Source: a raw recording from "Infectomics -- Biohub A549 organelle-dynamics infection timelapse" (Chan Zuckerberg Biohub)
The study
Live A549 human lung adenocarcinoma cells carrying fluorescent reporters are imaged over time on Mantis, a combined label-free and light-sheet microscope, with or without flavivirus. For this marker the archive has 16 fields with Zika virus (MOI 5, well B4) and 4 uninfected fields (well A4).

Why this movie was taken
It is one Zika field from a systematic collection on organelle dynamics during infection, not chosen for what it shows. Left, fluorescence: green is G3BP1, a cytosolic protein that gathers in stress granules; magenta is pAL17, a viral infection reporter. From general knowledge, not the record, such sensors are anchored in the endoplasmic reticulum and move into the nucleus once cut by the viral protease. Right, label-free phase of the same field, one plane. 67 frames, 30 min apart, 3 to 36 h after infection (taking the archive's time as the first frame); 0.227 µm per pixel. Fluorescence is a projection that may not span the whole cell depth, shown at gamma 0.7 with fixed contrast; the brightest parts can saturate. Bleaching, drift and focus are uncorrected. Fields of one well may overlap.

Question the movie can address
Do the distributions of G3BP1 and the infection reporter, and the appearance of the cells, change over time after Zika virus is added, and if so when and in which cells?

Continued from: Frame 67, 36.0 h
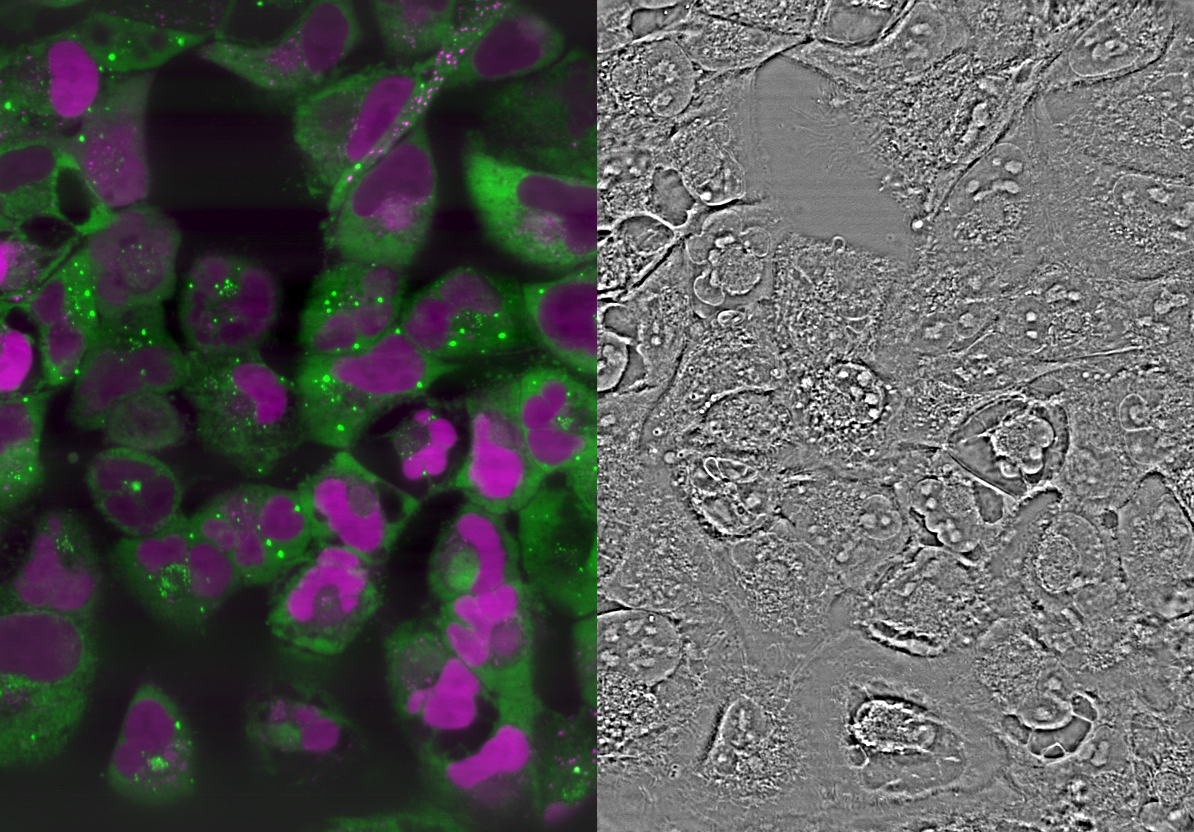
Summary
Zika needs the host's endoplasmic reticulum to make and process its polyprotein. pAL17 probably follows viral protease by entering the nucleus, while G3BP1 follows stress condensation. To about 12 h these A549 cells looked healthy: they migrated, closed gaps and divided, with diffuse G3BP1 and dim nuclear pAL17. From about 13.5 h nuclear pAL17 began to rise in a few cells, and by 15.5–17.5 h the rise was clear. Small G3BP1 puncta followed from about 16–17.5 h and then persisted and multiplied. Cells with raised pAL17 still divided at 19–20 and 23–24.5 h; envelope breakdown released the reporter and the daughters re-imported it. By 25.5 h about half of the nuclear regions held well over their surrounding pAL17. Two daughters of an importing cell filled with giant vacuoles at 22–28.5 h, flattened by 29 h, and later each abruptly leaked pAL17 from the nucleus. From about 28 h, descendants of the first importers curved or folded their nuclei around inclusions; several retracted and became foamy. A few cells fragmented, but most of the sheet survived to 36 h.

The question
Yes. Both reporters and cell appearance change with Zika, unevenly between cells. Scoring nuclear regions with more than 1.8 times the pAL17 of their surroundings, none were found to 13.5 h, 2 of 31 at 15.5 h, 6 of 35 at 17.5 h, 21 of 41 at 25.5 h and 18 of 38 at 36 h. A second field of the same well behaved similarly. In two uninfected fields only one of more than 1,200 scored regions passed, and G3BP1 puncta did not increase lastingly, while here detected puncta rose from about 50 at 3–15.5 h to about 330 at 36 h. Import began in the right-hand, lower-right and upper daughter cells; retraction and foaming came mainly after 30 h. Division, blebbing and lobed nuclei also occur without virus. One well per condition, and possibly overlapping fields, still limit the conclusion.

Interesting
1. Nuclei curve around round, G3BP1-containing inclusions, first in a vacuolated sister from about 22 h and later in descendants of the earliest importers. Replication factories are plausible: flaviviruses concentrate ER beside the nucleus [PMC10754076], and G3BP1 colocalises with Zika double-stranded RNA [PMC6613768]. Staining for double-stranded RNA, NS3 and ER, or correlative electron microscopy, would test this.

2. G3BP1 puncta do not simply mark uninfected bystanders. The upper daughter with many puncta imported pAL17 before the puncta became clear, and per-cell counts showed no consistent relation with nuclear pAL17. In Huh7 cells about 10% of Zika-infected cells held stress granules at 24 h [PMC6613768]. Staining for TIA-1 and poly(A) RNA, and cycloheximide, which dissolves true stress granules, would separate condensates from vesicles.

3. Both vacuolated sisters lost nuclear pAL17 to the cytoplasm within one 30-minute step, at 29.0–29.5 h and 33.5–34.0 h, without dividing. Rupture of envelopes weakened by vacuole pressure is the likeliest guess. An envelope-rupture marker such as BAF, a dye for plasma-membrane leakage, and ER, LAMP1 and dextran labels for the vacuoles would test it.

